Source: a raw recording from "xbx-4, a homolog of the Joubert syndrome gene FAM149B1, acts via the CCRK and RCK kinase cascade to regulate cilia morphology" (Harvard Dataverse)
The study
The authors study XBX-4, the worm homolog of the Joubert syndrome protein FAM149B1, in sensory cilia. They film GFP-tagged XBX-4 in amphid, phasmid and AWA cilia of live worms, wild type or mutant for dyf-18, which encodes the CCRK kinase.

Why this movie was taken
It is one of many recordings made to produce kymographs and measure particle velocities. All were deposited, including those filed as not moving or discarded, so movement should not be assumed. This one shows a wild-type head at the cilia of the AWA olfactory neuron. Grey is XBX-4::GFP (488 nm), expressed from a gpa-4-derived AWA promoter (promoter and tag order inferred from the file name). Dendrites and tissue autofluorescence may also appear. Single plane, 252 frames 0.301 s apart, 0 to 75.5 s; 512 x 512 px, 0.133 µm per pixel. No stimulus is recorded; age, immobilisation and body orientation are unknown. Frames are lightly smoothed, with fixed contrast (gamma 0.63), possible clipping of the brightest spots and no bleach correction. The stack was probably motion-aligned, so shifting black edges and whole-image jumps or rotations can be artefacts.

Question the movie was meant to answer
Where is XBX-4::GFP in wild-type AWA cilia, and does any of it move along them; if so, in which direction and how fast?

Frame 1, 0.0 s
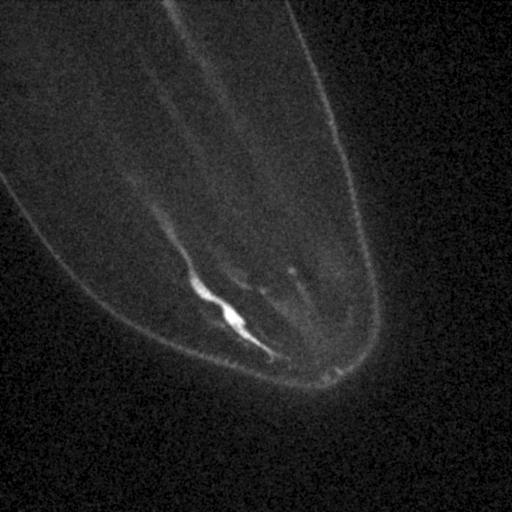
AWA is one of a bilateral pair of olfactory neurons in the worm's head. Its dendrite runs forward to the nose and ends in a branched cilium enclosed by the amphid sheath glia, where, from other work, receptors such as ODR-10 detect diacetyl. Cilia have no ribosomes, so proteins made in the cell body must pass the ciliary base and transition zone. Kinesin-2 motors then carry cargo tipward along microtubules and dynein returns it. The kinase DYF-18/CCRK, intact here, influences AWA axonemal microtubules and branching in published work. The recording asks whether XBX-4 rides this transport, diffuses, or is held in place.

At the start, XBX-4::GFP is concentrated at the dendritic ending and in the cilium rather than spread evenly through the neuron: the dendrite is dim, then two bright swellings follow, joined by a narrower neck. The first is probably the distal dendrite or periciliary compartment, the neck perhaps the transition zone, and the brighter second swelling the proximal cilium, though no marker confirms these borders. Beyond it, the ciliary shaft tapers over several micrometres toward the nose and ends in fine, fainter forks, so some XBX-4 reaches distal branches. Part of this gradient may simply reflect thickness and focus. Fainter nearby streaks could be the out-of-focus partner AWA or autofluorescence. One frame cannot show transport.

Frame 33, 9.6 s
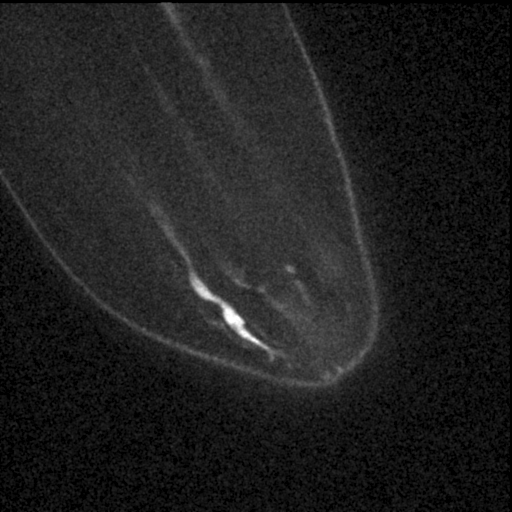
AWA keeps the same XBX-4 layout over these ten seconds, but the signal's balance drifts slightly tipward. The two swellings at the ciliary base persist with the narrower neck between them, and the protein still extends through the shaft into the distal forks. Meanwhile the dendrite and first swelling lose about 15 to 20% of their signal, far more than the roughly 2 to 3% fade of the surrounding tissue, so bleaching alone does not explain it.

The proximal shaft gains about 15%, mostly after 7 s. I would not call this tipward delivery: neighbouring faint structures also change in appearance, so slight tilt or focus drift is a simpler explanation. A faint XBX-4 spot lies just beyond the visible end of the forward branch from the first second; it shifts slightly only when the whole fork does, so it is probably a bend or tip rather than cargo. No discrete XBX-4 particle can be followed along the shaft. In other C. elegans cilia, IFT runs at roughly 0.5 to 1.2 µm/s, so a train would cross several micrometres of shaft in this interval, and weak ones could be hidden by the bright standing pool. Transport remains unproven rather than excluded.

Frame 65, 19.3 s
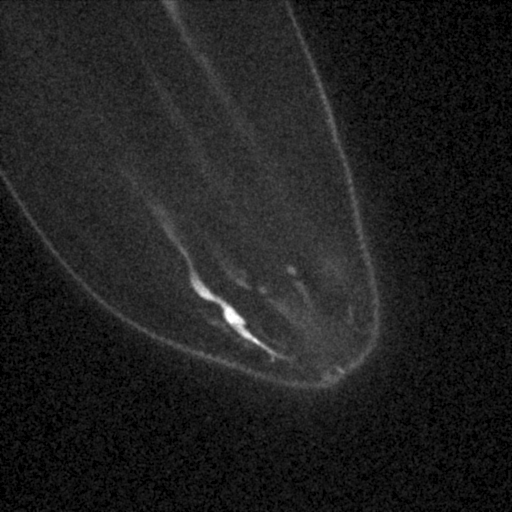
AWA continues to hold most of its XBX-4 at the ciliary base. Both swellings and the neck between them stay in place, so nearly twenty seconds have passed without visible net redistribution into the shaft or back into the dendrite. The swellings look slightly less intense than before, which modest bleaching or a focus change could explain without protein leaving.

The main difference is at the distal fork, where the forward-running branch becomes easier to follow and the short side branch looks thinner. XBX-4 therefore occupies at least two distal branches, but I would not call this growth or delivery. The branch varies in clarity rather than lengthening steadily, and nearby faint structures sharpen or fade as well, so it is probably moving through the focal plane. No XBX-4 spot can be followed along the shaft in either direction, leaving a retained pool, diffusion and weak IFT all possible.

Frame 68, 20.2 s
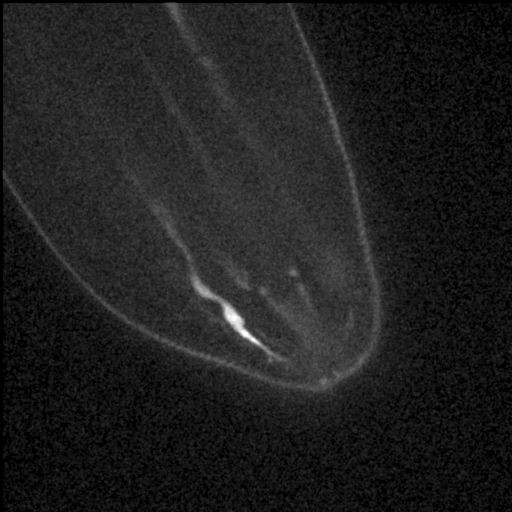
AWA's cilium has most likely tilted slightly through the focal plane within this second, rather than moved its XBX-4. Both basal swellings dim and the first looks slimmer, while the shaft just beyond the second stays bright, so the signal's peak seems to extend tipward. The distal fork also shifts in clarity: the forward branch stays visible and the side branch blurs.

Taken alone, this could suggest XBX-4 leaving the base for the shaft. However, the faint process beside the second swelling fades and the cuticle at the nose changes too, which transport inside AWA would not cause. The whole head also shifts, with alignment contributing. At typical worm IFT speeds, trains would advance only about 0.5 to 1 µm in this time, too little to drain two swellings, and diffusion alone would not concentrate protein in the shaft. No separate XBX-4 spot advances from frame to frame, so direction and speed remain unmeasured.

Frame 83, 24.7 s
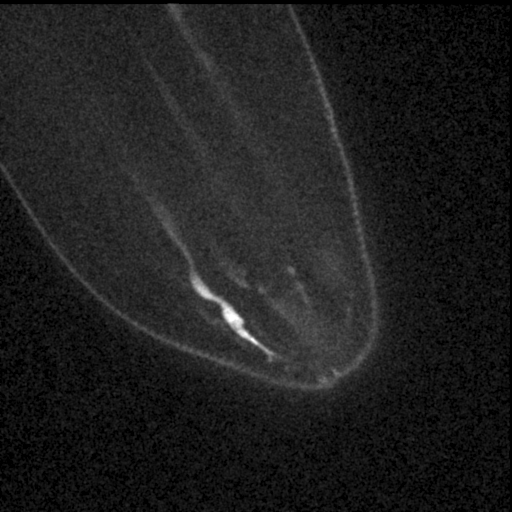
AWA's basal XBX-4 pool recovers most of its brightness, which supports a cilium tilting back through focus over a stable pool. Both swellings are fuller and brighter than at 20.2 s, especially the first, and the faint process beside the second swelling has reappeared with them. The recovery also makes bleaching a poor explanation for the earlier dimming, since bleached GFP would not return this way.

The proximal shaft dims by about 15% as the base brightens, so retrograde return of XBX-4 has to be considered. Against it, dendrite, both swellings, neck and shaft all switch together within about one second near 24 s, across some 20 µm of neuron, and the head's outline and pharyngeal structures shift with them. At typical IFT speeds a train would cover only about 0.5 to 1.2 µm in that second. At the distal fork, the short side branch sharpens while the forward branch nearly disappears. The two branches probably lie at different depths, so I would not read this as retraction or as XBX-4 switching branches. No spot can be tracked along the shaft, so a standing pool remains the clearest finding.

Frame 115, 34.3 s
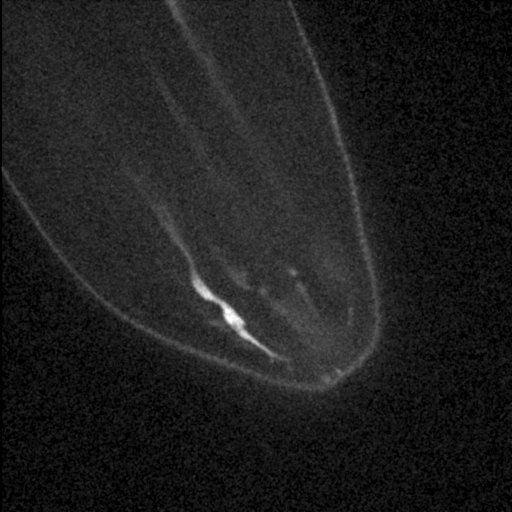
AWA keeps its basal XBX-4 pool while the distal fork changes appearance again: the forward branch, nearly lost at 24.7 s, is visible for roughly 2 µm, and the short side branch has blurred. The forward branch had already come back within a second and was visible beside the side branch several times up to about 31 s, then faded before returning. This fits branches at slightly different depths whose focal ranges overlap. Regrowing a branch repeatedly and that quickly would require rapid extension of membrane, and probably microtubules, and no steadily advancing tip is visible.

The proximal shaft is about 10 to 15% dimmer as the forward branch brightens, which could be mistaken for XBX-4 moving tipward. However, the first swelling brightens slightly at the same time and faint structures on the pharyngeal side of AWA blur, so tilt explains these changes more simply. Both swellings and the neck persist, showing no net emptying of the base after 34 seconds. That stability is still compatible with balanced exchange by diffusion or IFT; no XBX-4 spot can be followed, so neither direction nor speed can be assigned.

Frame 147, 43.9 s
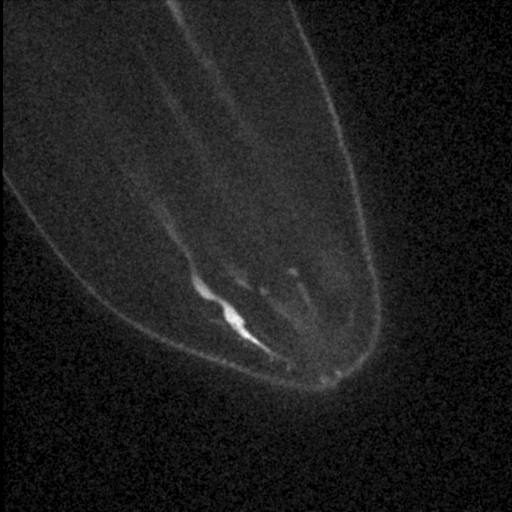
AWA's XBX-4 signal is again weighted toward the tip, most likely because the dendritic ending is tilting out of focus as the cilium comes into it. The first swelling fades mainly in the last few seconds, while the second stays bright and its peak spreads into the proximal shaft, much as at 20.2 s. Uniform bleaching would not dim one swelling and brighten the shaft. XBX-4 passing from the periciliary region into the cilium could, but faint structures on the pharyngeal side of AWA sharpen at the same time, and the earlier dimming reversed, so focus is the simpler explanation.

At the fork, the forward branch is faint and a small XBX-4 spot lies near its far end, roughly 3 µm from the branch point. A fainter patch was already there at 34.3 s and no spot is seen travelling out to it, so it is probably a branch tip or bend coming into focus rather than arriving cargo. Transport remains unmeasured.

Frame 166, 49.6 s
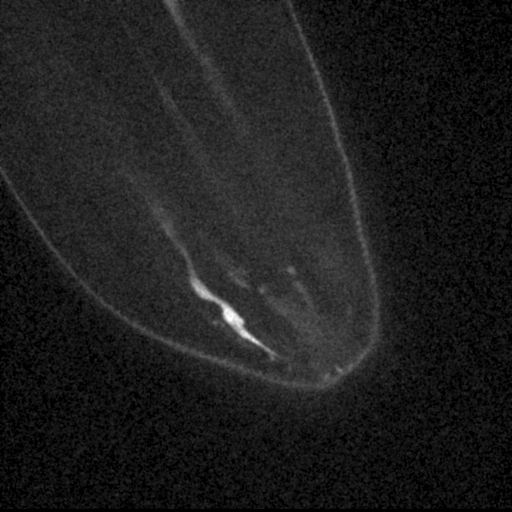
AWA's basal XBX-4 pool recovers its earlier shape, so the tipward weighting at 43.9 s was again temporary. The first swelling and the adjoining dendrite are brighter by about a third, and the peak in the second swelling sits back toward its base. The proximal shaft dims by about 15% as they recover, so a shift of XBX-4 from shaft to base could be imagined. However, the whole stretch from dendrite to shaft switches within about one second near 45 s, too fast for IFT to redistribute it. This second recovery, like the one at 24.7 s, fits a dendritic ending rocking through the focal plane better than XBX-4 shuttling between base and shaft, although local exchange could continue unseen.

At the fork, the short side branch sharpens while the forward branch fades. The distal spot dims to a faint patch near its former place, with no visible run back toward the branch point, which supports a fixed tip or bend leaving focus rather than cargo departing. The faint process beside the second swelling now appears as a small spot, probably a different section of it. No XBX-4 particle can be followed along the shaft, so direction and speed remain unmeasured.

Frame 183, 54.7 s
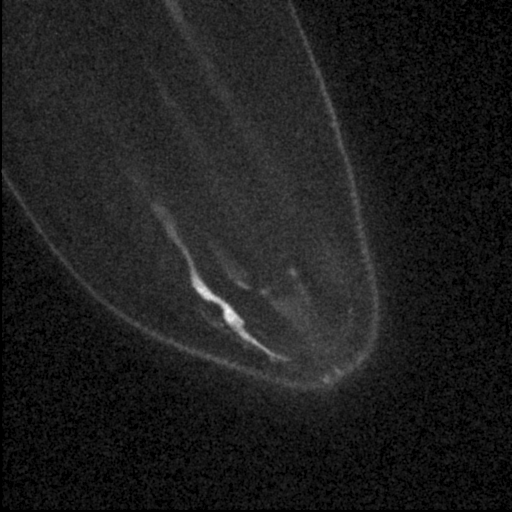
AWA's ending shifts abruptly in depth at about 54 s, the largest single change in XBX-4 signal so far. Within roughly two frames the dendrite and first swelling brighten by about half, the proximal shaft loses about 40%, and the forward branch comes into view as one continuous extension of about 2.5 µm. Until then the base had been slowly dimming while the shaft brightened.

IFT would cover at most about 0.7 µm in that time, yet the change spans more than 20 µm of neuron at once, and no XBX-4 spot leads it. XBX-4 therefore cannot have been carried out of the shaft in both directions, and bleaching could not brighten the dendrite. The faint process beside the second swelling also lengthens into a curved line and an arc on the pharyngeal side brightens. The head's outline barely moves sideways, so the motion is mostly in depth. The end-to-end rocking I favoured earlier is too simple, since dendrite and forward branch now brighten together; a curved ending moving through focus fits better. Both swellings and the neck persist, and XBX-4 transport along the cilium remains unresolved.

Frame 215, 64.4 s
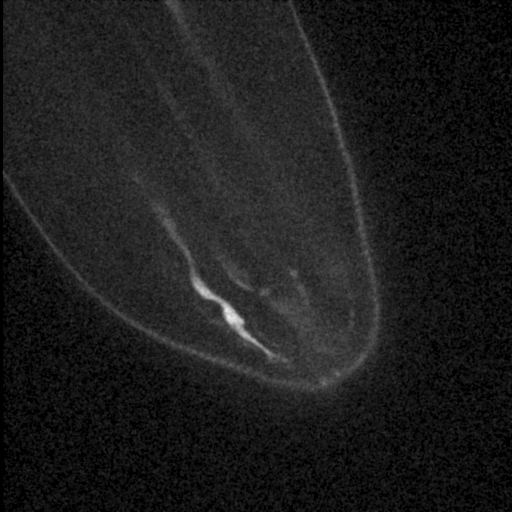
AWA still holds its XBX-4 mainly in the two basal swellings after 64 seconds, with no visible net emptying into the dendrite or cilium. For most of this interval it keeps the arrangement reached at about 54 s: a brighter dendrite and first swelling, and a proximal shaft about 40% dimmer than before. Because the shaft does not return quickly this time, the cilium has probably settled at a new depth. In the last second the dendrite and first swelling lose about a quarter of their signal as the shaft begins to brighten. This resembles the earlier reversible episodes. The faint process beside the second swelling fades and the head's outline shifts with it, so a depth change remains the likelier cause.

At the fork, the forward branch, continuous at 54.7 s, now shows a weak stretch and then a faint patch roughly 2 µm beyond the branch point, while the short side branch is broader. A cargo cluster could make such a patch, but XBX-4 already filled that stretch and no spot is seen travelling to it. An undulating branch partly out of focus is probably enough to explain it. A persistent basal pool does not mean immobile molecules: balanced exchange could continue unseen, so no direction or speed can be assigned.

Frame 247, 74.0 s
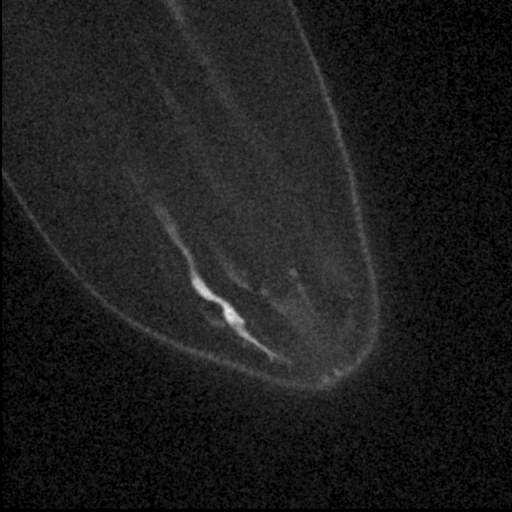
AWA's XBX-4 is still concentrated in the two basal swellings at 74 s, but the shaft has not regained its earlier brightness. The tipward weighting first deepens: the first swelling reaches its dimmest near 66 to 67 s as the proximal shaft brightens. Within about two seconds the dendrite and first swelling then recover and the shaft dims again. Retrograde return of XBX-4 could produce this, but the faint process beside the second swelling reappears as a curved patch and the head's outline shifts over the same seconds, so another depth change is likelier.

At the fork, the forward branch becomes continuous within about three seconds, filling the weak stretch seen at 64.4 s, then fades as the short side branch sharpens. The filling weakens the cargo-cluster reading of the earlier patch and fits a branch undulating through focus.

XBX-4 therefore occupies the ciliary base, shaft and at least two distal branches. Compared with the start, the proximal shaft is about 45% dimmer while the surrounding tissue has faded by about 18%. Most of that loss came in the single step at 54 s, which points to a lasting change of focal depth on top of bleaching rather than slow export. No particle could be followed, so direction and speed remain unmeasured. Photobleaching recovery would better distinguish retention from balanced exchange.

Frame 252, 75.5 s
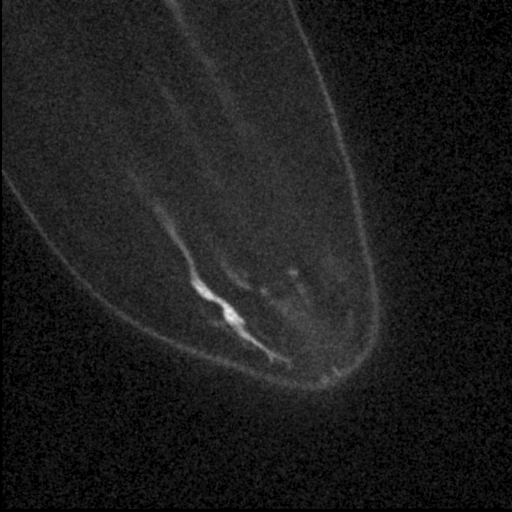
AWA's two distal branches are visible together, most likely because both lie within the focal depth at this moment, as they have at intervals before. The forward branch, only a faint trace at 74.0 s, brightens along roughly 2.5 µm to a slightly hooked end, while the short side branch stays clear. The trace already reached about that far, and the hook lies where the faint distal spot was seen from the first second, so XBX-4 did not have to travel out within 1.5 s. IFT at its usual worm speeds would cover at most about 2 µm, and no spot leads the change.

The branches therefore occupy overlapping depths, as expected if the fork tilts or bends slightly. A pharyngeal-side streak sharpens over the same second, again favouring a depth change.

Both swellings and the neck persist, so XBX-4's basal enrichment holds to the last frame. Its exchange, direction and speed remain unresolved here.

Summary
AWA builds XBX-4 in its cell body and must pass it through the dendrite and ciliary base before it can reach the cilium. In other worm cilia, kinesin-2 and dynein drive such traffic, while soluble proteins can also diffuse. Throughout 0 to 75.5 s, AWA keeps XBX-4::GFP enriched in two basal swellings joined by a neck, probably the periciliary region and proximal cilium, with weaker signal in the dendrite, shaft and distal fork. The swellings and neck hold about 60% of the traced signal for most of the movie. The balance switches tipward near 20, 41 and 64 s and recovers near 24, 45 and 68 s. Most of these switches take about a second, with the slowest over two to three seconds. The largest change, at 54 s, takes about two frames: dendrite and first swelling brighten by half, the shaft loses about 40%, and the forward branch appears. The shaft stays dim to the end apart from a partial recovery near 66 s. Such switches span over 20 µm of neuron at once. Around 20, 24, 64 and 68 s the cuticle and pharyngeal structures shift too, and around 54 s other faint structures change, so a curved ending moving through focus explains them better than XBX-4 transport. The surrounding tissue fades smoothly by about 18%, an estimate of bleaching. The shaft's loss of about 45% exceeds that, probably because the focal depth settled differently after 54 s, although some real loss cannot be excluded.

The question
The movie answers this partly. Location is fairly clear: XBX-4::GFP is strongest in the basal swellings, continues through the shaft and reaches at least two distal branches, as 0.0 s and 75.5 s show best. The base, neck and cilium borders remain inferred because no compartment marker is present. Movement is not demonstrated. A kymograph of all 252 frames shows vertical, standing bands and focus steps but no convincing track in either direction. Artificial spots about a fifth as bright as the local shaft, added at 0.7 µm/s, were all recovered there, so repeated bright XBX-4 trains should have been seen; in the dim fork the limit is nearer a third. One slow candidate at the fork in the first 12 s is the whole fork shifting, because its branch point and tip move together. I therefore cannot give a direction or speed. Weak IFT, diffusion and balanced exchange all remain possible; IFT does run in AWA's proximal stalk in other work (PMC11593760).

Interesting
First, XBX-4 fills the neck continuously between the swellings. If the neck is the transition zone, AWA does not exclude XBX-4 there, and the protein may pass through it or bind within it. The neck is clear, but its identity is uncertain. Co-labelling with MKS-5 and photobleaching the second swelling would test this.

Second, the second swelling keeps an abrupt shoulder on its tipward, pharyngeal-facing side, visible at 0.0, 54.7 and 75.5 s. In electron microscopy AWA has one transition zone and a middle segment of about 1.2 µm before it branches (PMC3965213), so the shoulder could mark the root of another branch, or a local widening of the cilium. I am confident it persists but unsure what it is. A membrane marker with z-stacks, or electron microscopy, could decide.

Third, the distal fork changes visibility repeatedly and often shows both branches, while a faint spot at the forward branch's hooked end recurs in the same place from the first second. Passive tilt is likeliest, but the branches might flex independently. My confidence in independent bending is low. Fast volumetric imaging with a membrane marker and a fixed reference in the surrounding tissue would separate the two.

